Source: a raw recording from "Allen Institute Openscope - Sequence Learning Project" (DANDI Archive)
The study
Head-fixed mice on a running wheel passively watch three 2 s natural movie clips (A, B, C) while a multi-plane two-photon microscope images four visual cortical areas at two depths each. It asks whether cortical neurons come to predict a learned sequence, and whether this is common to several areas.

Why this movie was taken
It is one of many recordings, not chosen for what it shows. It is an excerpt of a training session, 12 min in: fixed order A-B-C, repeats 124-134 of 500, after one earlier such session. Awake male mouse 703100, 136 days old, Cux2-CreERT2;Camk2a-tTA;Ai93(TITL-GCaMP6f); posteromedial visual cortex (PM), 167 µm deep. GCaMP6f in upper-layer excitatory neurons brightens when a cell fires. Left: fluorescence, fixed contrast. Right: dF/F against each pixel's median in this clip, 0% (black) to +93% (white), so steady activity is hidden; flickering speckle is noise. 161 frames, 0-59.58 s, about 0.37 s apart, each averaging 4 raw frames, which blurs fast events. Pixels 1.18 µm; cropped, shrunk, smoothed; motion-corrected by the authors. Clips run back to back: A starts at -1.2, 4.8, 10.8 s and every 6 s; B and C follow at 2 s steps. The mouse runs throughout (3 s means 14-26 cm/s).

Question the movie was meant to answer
Which cells in this field change brightness, when, and does their activity bear any relation to the clips or to running?

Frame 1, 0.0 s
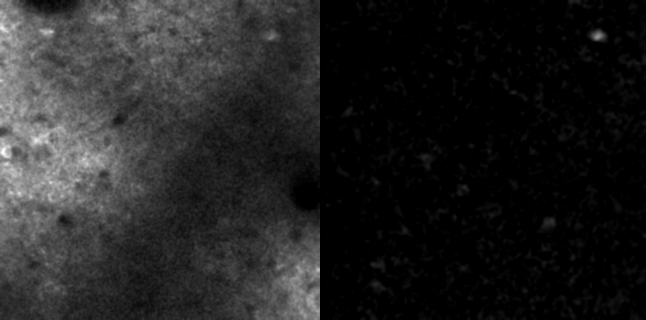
This field holds upper-layer (mostly layer 2/3) excitatory neurons of PM, a higher visual area, in an awake, running mouse. When one of these cells fires, calcium enters through voltage-gated channels and binds GCaMP6f, so its cell body brightens within a fraction of a second and fades over roughly a second. The diffuse glow between somata is neuropil, the mesh of labelled dendrites and axons. The large dark discs at the top and right edges are probably blood vessels, which lack the indicator. The broad dim band across the field is probably the shadow of a vessel nearer the surface, and cells under it will be harder to detect.

PM neurons receive input from primary visual cortex, and in other work mouse visual responses also vary with running and arousal. Repeating A-B-C in fixed order tests whether experience makes these cells anticipate the next clip.

Now, 1.2 s into clip A, the population is mostly near its baseline. One compact, soma-sized source near the upper right edge stands well above its median, probably a neuron that has fired recently. A few fainter patches, one of them ring-like as expected for cytoplasmic indicator around a nucleus, may be weakly active cells. A single frame cannot link any of them to the clip or running.

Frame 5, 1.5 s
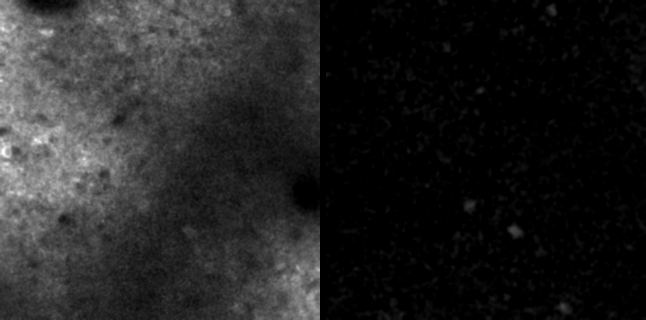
Different neurons fire in brief, staggered bouts as clip A gives way to B (B starts at 0.8 s), while most of the field stays quiet. The cell active at 0.0 s is back near baseline by 0.4 s, when a neuron near the top edge brightens along with a thin process, probably a dendrite lying in the plane. A second, stronger neuron to its left peaks at 0.7 s, also with a process, as a few weaker cells in the middle and lower field come up. One of these, below the centre, is brightest at 1.1 s. By 1.5 s nearly all have faded and only a few weak sources remain, including one newly visible.

Decay within about 0.4-0.8 s, somewhat faster than I suggested, fits short bursts of a few spikes. The top cell rose before B, so B cannot have driven it. The 0.7 s frame may straddle the switch, and one pass cannot separate late-A responses, anticipation of B and spontaneous or running-related firing.

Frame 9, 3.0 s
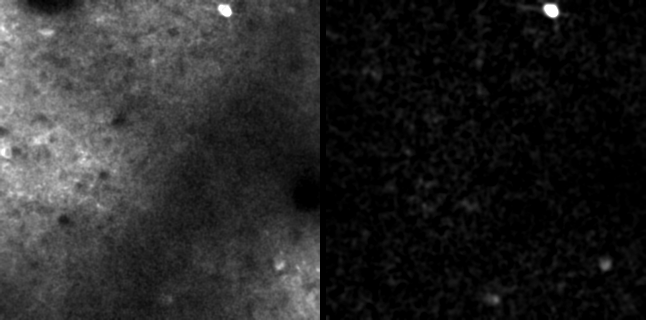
Two neurons fire strong bouts one after the other, so activity passes between single cells while most of the population stays near baseline. Midway through B, a neuron at the lower right rises from baseline by 1.9 s, with thin processes beside it that are probably its dendrites, and peaks at 2.2 s. It has mostly decayed by 3.0 s, which suggests its burst ended before C began at 2.8 s. The cell below the centre that peaked at 1.1 s is dark by 1.9 s. The weak one near it, newly visible at 1.5 s, is a different cell, stays lit until 2.2 s and then fades.

The neuron at the top edge, faint at 1.5 s, climbs steadily to about 40% above its median by 2.6 s and then jumps beyond the display range by 3.0 s, with a process extending from the soma. Its rise begins more than 1 s before C, so C cannot have started it. The jump falls around C onset and could be late-B drive, anticipation, spontaneous bursting or a fast added response to C. Only recurrence at the same phase of later cycles would favour a clip-related cause.

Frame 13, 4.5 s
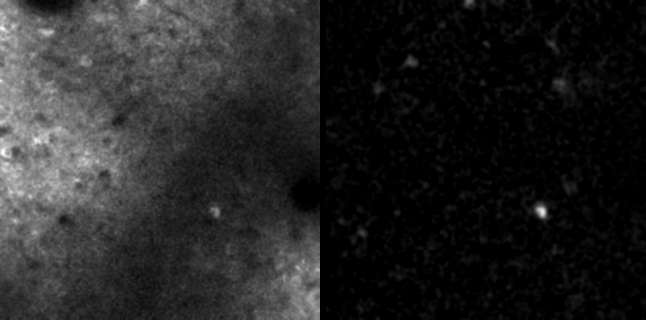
Midway through clip C, PM activity keeps passing between single neurons. As the top-edge cell decays to near baseline by 3.7 s, a neuron in the upper left goes from baseline to beyond the display range within one frame, by 3.4 s. Several fine dendrites radiate from it, probably as spikes invade them and open calcium channels. By 3.7 s the dendrites have faded while the soma is still saturated, as expected because thin processes, with more membrane per volume, clear calcium faster. The burst was probably over by then, and the soma has nearly faded by 4.5 s.

A weaker neuron at the bottom, already lit at 3.0 s, is quiet by 4.1 s. A cell in the vessel shadow then appears at 4.1 s and strengthens by 4.5 s, so strong firing is detectable there.

Both the upper-left and shadow cells rise well inside C, which suits responses to different moments of its content, but spontaneous or running-related bursts remain possible.

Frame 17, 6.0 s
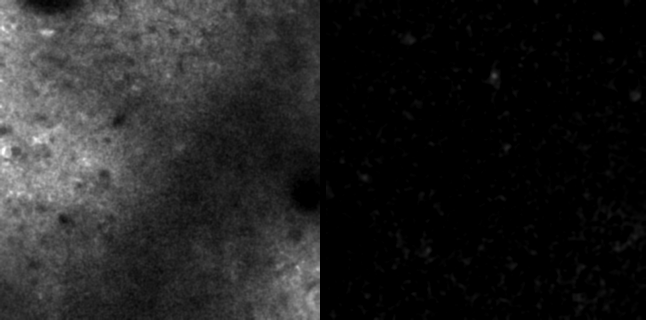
At the C-to-A switch (4.8 s), PM goes from one neuron at a time to a short overlapping bout in several cells, then quiets. The shadow cell has largely decayed by 4.8 s, when two neurons in the upper field brighten. One was already faintly lit at 4.5 s, so A did not start its rise, and the other brightens in the frame at A's onset, which leaves little time for a visual response. By 5.2 s others join, most strongly one in the upper right, with weaker cells at the right edge and upper left. At 5.6 s a different upper-central neuron peaks with fine processes as most others fade. The cells that join from 5.2 s suit visual drive from A, while those lit at 4.8 s suit late-C drive or anticipation. A running- or arousal-related upswing could contribute to both. A faint field-wide rise at 4.8 s is probably neuropil activity, though a small brightness shift is possible.

At 6.0 s, the same phase of A as at 0.0 s, only weak sources remain. The upper-right neuron that peaks at 5.2 s is the same source that was lit at 0.0 s. By 6.0 s it has faded almost completely, so its firing in A varies in strength or duration, and at 0.0 s it was probably part-way through an A response.

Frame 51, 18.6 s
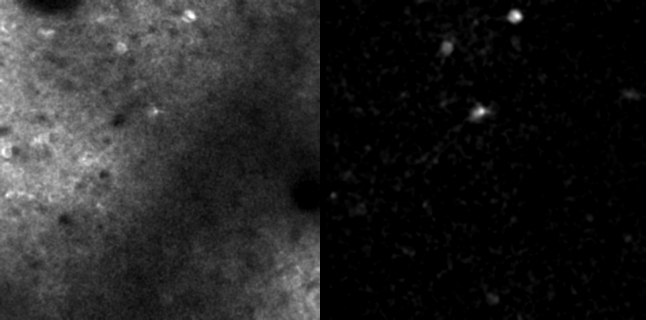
PM now shows activity tied to the sequence: several neurons fire at the same clip phase in different cycles. Late in A, the same three cells in the upper field, one with a long, thin dendrite, are lit at 12.7 s and again at 18.6 s. The upper-left neuron fires early in C again, saturated at 9.3-9.7 s and weaker at 15.6 s. The upper-right cell at 17.1 s, then the upper-central one with fine processes at 17.9 s, repeat the order seen after A's onset near 5-6 s. A top-edge neuron saturates around C's onset (8.9, 14.9 s), as at 3.0 s, and the shadow cell fires late in C (10.4, 16.4 s), as at 4.5 s. Just as A begins (16.8 s), long dendrites near the top light faintly.

This recurrence favours clip drive and weakens my running or spontaneous alternatives, since the running speeds show no 6 s rhythm at 3 s resolution. Responses still vary: the lower-right cell fires strongly late in B at 8.6 s but not near 14.2 s. Two left-side cells fire in both B and C, so tuning is not always to one clip. The top-edge cell is again lit before C, here from 13.8 s, but fixed order cannot separate late-B drive from anticipation.

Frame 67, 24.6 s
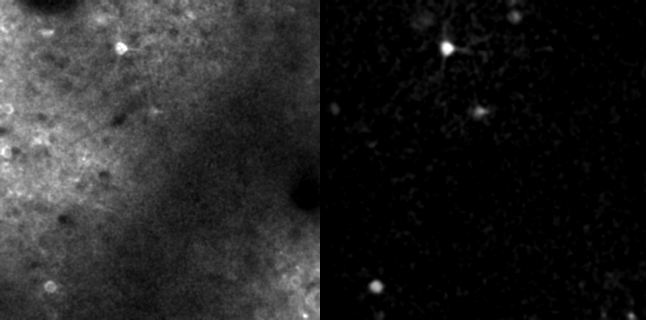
PM repeats its late-A response: at 24.6 s, the phase of 18.6 s, the same three upper-field neurons are lit. Their strengths shift, though, the left one now saturated with short dendrites showing and the other two weaker. The clip probably selects these cells while internal state or spontaneous input sets how hard each fires.

Early in C, the upper-left neuron stays silent for the first time (21.4 s), while two left-side neurons saturate (21.2-21.6 s) and the top-edge cell fires on time, after glowing again before C (20.5 s). The skip is therefore not a pause of the whole population. The shadow cell follows late in C (22.3 s), and the upper-right cell fires strongly just after A begins (23.1 s). A bottom-left neuron, lit mid-B (19.7 s) and again late in A (24.2-24.6 s) but not at 18.6 s, is only loosely phase-tied.

At 22.7 s, around the C-to-A switch, long branching dendrites light near the top, and the branches have faded by 23.5 s. This is probably a burst invading one or a few neurons' arbors. The same branches lit more faintly one cycle earlier (16.8 s), which favours a tie to the clips, though two occurrences are weak evidence.

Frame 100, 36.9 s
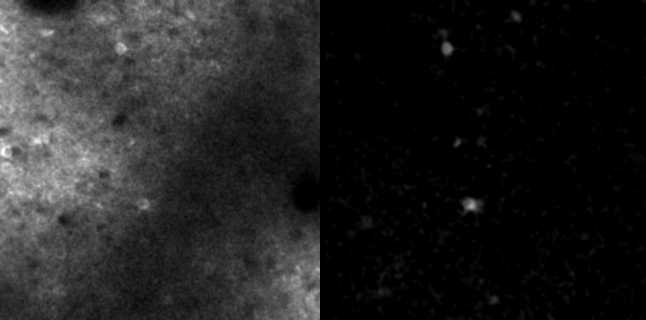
PM again runs through much of the same relay of neurons, which strengthens the link to the clips. The top-edge cell glows late in B (32.4 s) and is already saturated in the frame at C's onset (32.8 s), which leaves little time for a visual response and argues against C as the cause. As it fades, an upper-left neuron goes beyond the display range (33.5 s). The vessel-shadow cell fires late in C (34.3 s), and the upper-right cell follows soon after A starts (35.0-35.4 s).

The long dendrites near the top light at 28.7 s and again at 34.6 s, close to the phase of 16.8 and 22.7 s, so I now think that event is probably clip-tied. Because it begins about 0.2 s before A, it could reflect late-C content or anticipation of A.

The cell below the centre is lit at A-to-B both now and at 30.9 s, near its 1.1 s peak phase. The upper-field neuron that saturated at 24.6 s is still rising at 36.9 s but reaches only a moderate level. The bottom-left neuron, lit at 36.1 s, again fires in A but with looser timing. Timing thus recurs more reliably than strength, but familiarity cannot be inferred without comparing sequences.

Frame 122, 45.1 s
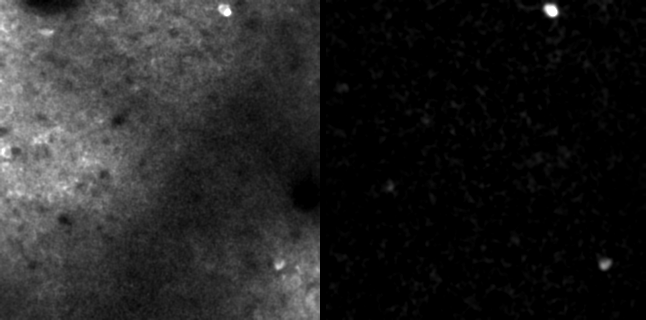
PM runs the relay again, and the lower-right neuron now proves more sequence-tied than I suggested at 18.6 s: it fires late in B in both cycles, moderately at 38.4 s and strongly at 44.3-44.7 s, close to the phase of its 2.2 s peak, so its absence at 14.2 s was probably a skipped response. The top-edge cell begins to glow over 1 s before C in both cycles (37.6, 43.6 s). It is already strong at 38.4 s and saturated by 38.7 s, just before C, but saturates only by 45.1 s in the next cycle. C cannot have started these bursts, which favours late-B drive or slow build-up, without excluding anticipation.

The long dendrites near the top light again just before A (40.6 s), alongside a shadow cell; the upper-right cell follows in A (41.3 s).

Reliability differs between cells. The upper-left neuron is missing at 39.8 s, and central and bottom-left cells lit at 39.1 s are quiet one cycle later. The bottom-left one lies beside the cell seen at 36.1 s. Just after the A-to-B switch, the cell below the centre peaks at 37.2 and 43.2 s, at about 130% and then 90% above its median, while the upper-field neuron strengthens from about 40% to saturation. Such opposite shifts suggest cell-specific variability, probably local input, rather than only a shared running or arousal gain.

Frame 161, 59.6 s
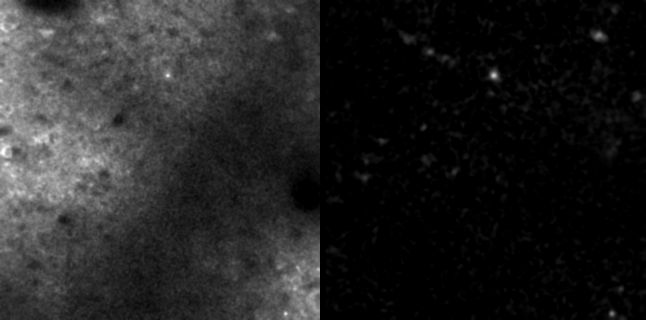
PM completes more passes through the relay, and the top-edge cell fires twice in one of them. It bursts early, near 55.9 s and about 0.9 s before C, decays only partly by 56.6 s, and saturates again at C's onset (57.0 s), as it did one cycle earlier (51.0 s). Its usual burst therefore keeps its time, and the earlier one is an extra. C cannot have caused that extra burst, which favours drive from B, with anticipation still possible.

The lower-right neuron saturates in B (49.9, 56.2-56.6 s). The upper-left one, after its gap at 39.8 s, fires early in C three times running (45.4, 51.4, 57.3 s), more weakly in the middle one. The long dendrites near the top are barely visible in the two previous C-to-A switches but light again at 58.8 s, with the shadow cell fading. They start to brighten by 58.5 s, before A's onset, so A is an unlikely cause.

The upper-right cell peaks about 0.4 s into A in both last cycles, equally strongly (53.2, 59.2 s), with a second rise at 54.0 s only in the first. The upper-central cell recurs at 0.8 s into A (53.6, 59.6 s), somewhat weaker the second time, while a cell in the lower field drops out. The sequence thus probably sets when these neurons tend to fire. Trial-to-trial state or local input probably sets whether and how strongly, but running's share remains unresolved.

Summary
Upper-layer PM neurons fire sparse, brief bursts in a relay that restarts with each 6 s A-B-C cycle. Calcium entering during spikes brightens each soma, sometimes with its dendrites, and most cells fade within about a second. Activity follows a steady order. The upper-right neuron (5.2 to 59.2 s) and then the upper-central one (5.6 to 59.6 s) fire after every one of ten A onsets, one of them sometimes weakly. Three upper-field cells are active late in A or as B begins (12.7, 18.6, 24.6 s). The lower-right neuron fires in seven of ten B clips (2.2, 44.7, 56.2 s). A top-edge neuron builds during B and is saturated around every one of ten C onsets (3.0, 33.1, 57.0 s). The upper-left neuron fires early in C, the shadow cell late in all ten C clips, and long dendrites near the C-to-A switch in six of ten. The source lit at 0.0 s is the upper-right neuron, probably in an A response already under way. The clips set when these cells tend to fire, while local input or state probably varies whether and how strongly. The relay shows no clear overall strengthening or fading over the minute.

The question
The movie answers this largely. For the clips, the relation is clear in many cells: their 6 s timing is far tighter than when each cycle's trace is rotated at random. The upper-left neuron fires 0.5-0.9 s into C in eight of ten cycles and is silent near 21.4 and 39.4 s. Other cells, such as the bottom-left one, are only loosely tied.

Prediction cannot be settled from a fixed order alone, because late-clip drive and anticipation look alike. A recording of the same field a day earlier, with clips and grey screens in random order after 500 A-B-C repeats, shows the same cells. The upper-left neuron fired in all five C clips and the upper-central one in all six A clips, whatever came before. The timing of these responses therefore needs no predictable order. That does not exclude learned changes in strength: the upper-right neuron fired strongly in only one of six A clips there, for which day, state or focus could also account.

Running does not explain the timing. The 3 s mean speeds show no 6 s rhythm, and response sizes in nine cells show no convincing link to speed. With ten cycles at 14-26 cm/s and no rest, a gain effect remains open. In other work running correlates on average with lower activity in PM during stimuli but with more reliable responses (PMC8967903).

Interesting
1. The upper-left neuron keeps tight timing but varies from saturated to silent. At 39.1 s the top-edge cell saturates while the upper-left one skips C, which argues against a population-wide lapse. Fluctuating local input near spike threshold could explain it. In V1, too, responses to movie moments keep their time while their gain changes across weeks (PMC8397750). Silence may hide single spikes, which are often undetected in this mouse line (PMC8060029). I am confident of the pattern, less of the cause. Test: correlate amplitude with running, pupil and neighbouring cells over all 500 repeats.

2. The top-edge neuron seems to answer C but probably answers B. It glows over 1 s before C (43.6 s) and once saturates just before it (38.7 s). In the random-order recording it was lit at the end of all ten B clips, whether A, B, C or grey came next, and at none of three C onsets that did not follow B. Late-B content, B's ending or slow build-up are all possible; anticipation of C is not needed. I am fairly confident. Test: vary B's length and final scenes.

3. Long dendrites near the top light close to the C-to-A switch (16.8, 22.7, 28.7, 34.6, 40.6, 58.8 s), beginning before A. They may carry back-propagating spikes from a soma outside this plane, or local dendritic events. The recurrence is clear, the origin unknown. Test: image soma and dendrites together at a faster rate, and follow C with another clip.

